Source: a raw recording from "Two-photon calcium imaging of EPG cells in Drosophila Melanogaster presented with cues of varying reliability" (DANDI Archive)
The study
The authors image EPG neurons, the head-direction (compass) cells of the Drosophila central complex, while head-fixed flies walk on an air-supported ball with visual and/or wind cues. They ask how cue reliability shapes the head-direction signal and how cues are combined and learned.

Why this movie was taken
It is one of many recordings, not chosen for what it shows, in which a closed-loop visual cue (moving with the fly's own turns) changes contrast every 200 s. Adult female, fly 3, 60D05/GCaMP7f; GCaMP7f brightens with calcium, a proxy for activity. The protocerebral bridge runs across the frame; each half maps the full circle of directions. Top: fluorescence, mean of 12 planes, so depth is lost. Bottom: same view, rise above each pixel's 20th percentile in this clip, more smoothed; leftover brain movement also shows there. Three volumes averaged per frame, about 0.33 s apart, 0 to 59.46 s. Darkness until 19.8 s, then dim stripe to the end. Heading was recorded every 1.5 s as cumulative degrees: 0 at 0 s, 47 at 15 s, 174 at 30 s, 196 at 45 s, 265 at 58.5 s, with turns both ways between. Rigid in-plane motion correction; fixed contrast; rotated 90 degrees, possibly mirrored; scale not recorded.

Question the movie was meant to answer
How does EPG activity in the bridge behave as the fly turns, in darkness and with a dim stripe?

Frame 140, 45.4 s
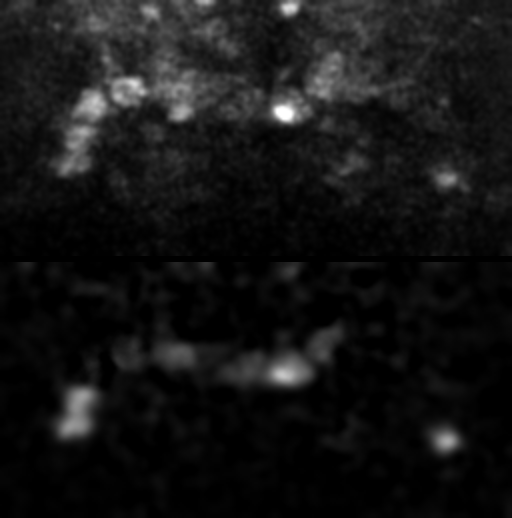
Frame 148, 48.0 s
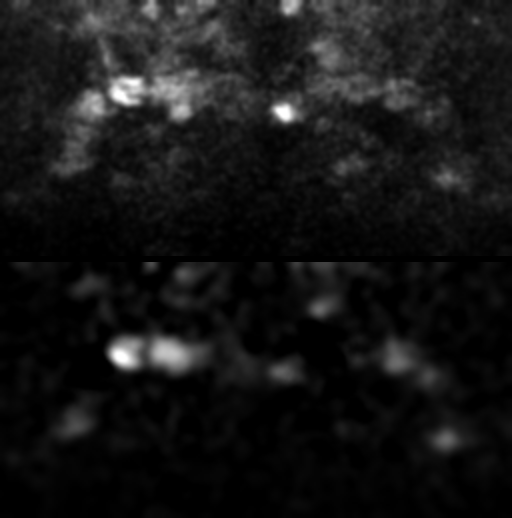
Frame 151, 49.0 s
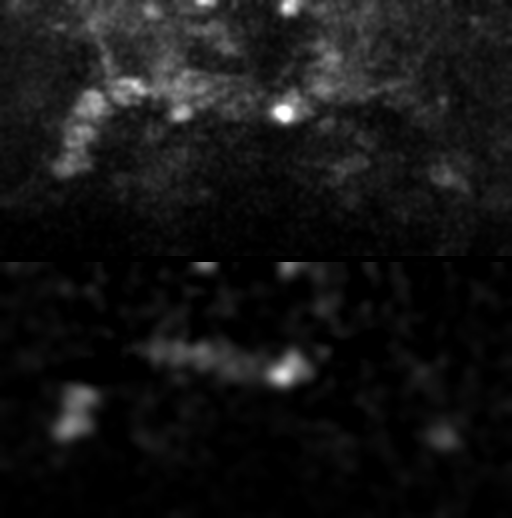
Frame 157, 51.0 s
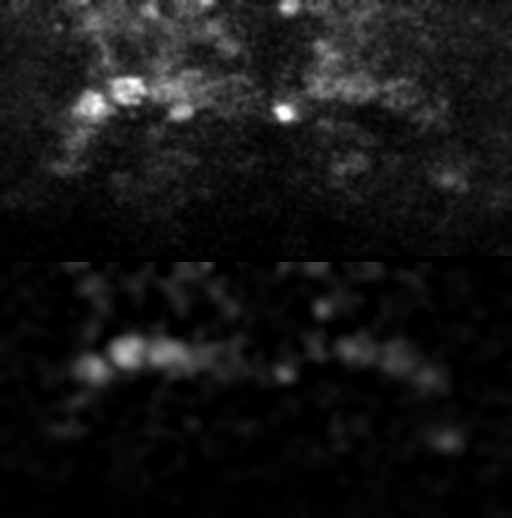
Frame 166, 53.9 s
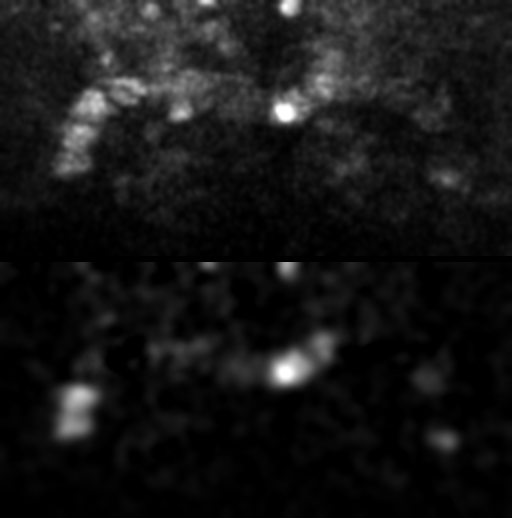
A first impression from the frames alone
The link between the EPG bump and heading breaks down, and mostly runs in the opposite sense, late in the dim-stripe period. Up to 31.5 s the bump moved outward in the first arm when heading rose and inward when it fell. From about 45 s it swings between the first arm's inner pair and the wrapped edge. In four successive steps (48-49.5, 49.5-51, 52.5-54, 54-55.5 s) its read direction is opposite to the heading change; at 57-58.5 s it is in the old sense but several times larger than the turn. EPG tracking normally improves with a landmark, so degradation with a stripe present is unexpected. Possible causes are slipping on weak visual input, conflict between stripe input and self-motion, or fast turns missed between 1.5 s samples. Moves of 90-150 degrees around a wrapped map also make the direction uncertain.

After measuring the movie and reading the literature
Fly compass loses its grip despite dim landmark
In one fly, about 25 seconds after a faint landmark appeared, the compass signal matched the recorded turns poorly and became broader and jumpier, but there is no sound evidence that it ran backwards.

What could not be tested comes first: heading at imaging rate, stripe position and the rest of the 200 s block are missing, so the cause is untested. This is one 15 s stretch in one of six flies.

The first reader made two claims: that the compass bump lost its link to heading late in the dim-stripe period, and that it then mostly moved the wrong way. The first largely holds; the second does not.

Fluorescence from 14 spots along the bridge forms a clean ring. Adding recorded heading to bump angle should give a constant. Its constancy was 0.36 in darkness, 0.96 from 19.8 to 31.6 s, 0.84 from 31.6 to 45 s and 0.31 after 45 s, where chance is 0.27. Only the 0.96 clearly beats shuffled heading; the 0.84 is matched by ignoring heading altogether. The fall from 0.96 to 0.31 has a permutation p of 0.003, for a window chosen afterwards. The mean offset had already moved by about 95 degrees near 32 s.

The bump changed too: vector strength fell from 0.60 to 0.28, fits worsened, and width rose modestly, from 115 to 133 degrees. Both bridge halves agreed and reference tissue stayed still.

Processing could have contributed. Baselines taken only from the late excerpt raise late accuracy to 0.53-0.56, against 0.10-0.31 with others, so the loss may be partial. Averaging three volumes would need sustained turns near 700 degrees per second to blur the bump this much. Averaging planes loses depth but does not by itself shift the offset (inference). Out-and-back turns between heading samples remain possible.

The opposite-sense claim rests on moves mostly above 90 degrees (7 of 9). Of the four named steps, two are opposite by shortest path. Reversed-sign fits are nominally better than shuffled heading, strongly so in one decoder, but are post hoc and vanish at some lags in the other.

None of five other flies fell to 0.31 with a stripe visible, but only two share this darkness-to-dim switch, and one of those, fly 13, drifted by 114 degrees.

The ordinary account fits best: the authors made the dim stripe barely better than darkness and report individual flies as low as 0.14, with wide bumps accompanying low accuracy. Against this, it is not certain that the stripe anchored the compass at all: a similar offset was present seconds before it appeared. Relative to that paper, what is left is a possible change of state within one block, resembling a sampling model but not testing it. I rate it low.

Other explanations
1) Fast turns missed between 1.5 s samples, smeared by averaging. For: frame-by-frame path sums reach about -300 deg per 1.5 s. Against: bump and heading are compared at the same instant; late sampled turns (median 26 deg) are not larger than in the tracked window (40 deg) or in fly 1 (33 deg at accuracy 0.93); blurring the bump from 0.60 to 0.28 within one frame would need about 700 deg/s sustained. Sampled turns cannot exclude out-and-back turns. About 15%.
2) Partial loss exaggerated by baseline and a weak signal. For: late accuracy 0.10 to 0.56 by baseline choice; 33% of late frames fit poorly. About 15%.
3) True sign inversion. For: reversed-sign strength 0.45-0.70. Against: decoder- and lag-dependent in PVA, large ambiguous moves, post hoc. About 5%.
4) Brain movement, or two coexisting bumps. Against: stable reference region; single peak in 96% of late frames; no pair of offset bands, though heavy smoothing could hide close peaks. About 5%.

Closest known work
Nearest: PMC12321575 (opened in passages): same dataset and condition; low accuracy with wide bump in some flies. Left as new: only the change within one block of one fly.
PMC10060160 (opened in passages): mouse HD cells drift without cues, and network gain predicts drift and realignment. Differs: mouse, cue removal and shift.
PMC9729112 (opened in passages): fly EPG bump often fails to track a rotating cue in open loop; dopamine-neuron stimulation improves it. Differs: open loop, stimulation.
PMC13450861 (opened in passages): model in which uncertainty makes the bump wander so its time average looks wide. Theory only.
PMC5440168, PMC12724720: abstract only; background.

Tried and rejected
Gain scan -3 to +3: no gain restores the late period (best 0.55 at -2 and -1.5 close at 0.54). Lag scan with PVA: late accuracy at most 0.33. Three-frame smoothing: 0.27 late, 0.97 in the tracked window. Two bumps: single peak in 96% of late frames. One-way rotation after 45 s: net -1274 deg with PVA, -210 with PC, so not robust. Heading-ignored control: shows the 0.84 at 31.6-45 s is no proof of tracking. Rebaselining: lowers confidence in complete loss. Drift, focus, duplicate frames: none found.

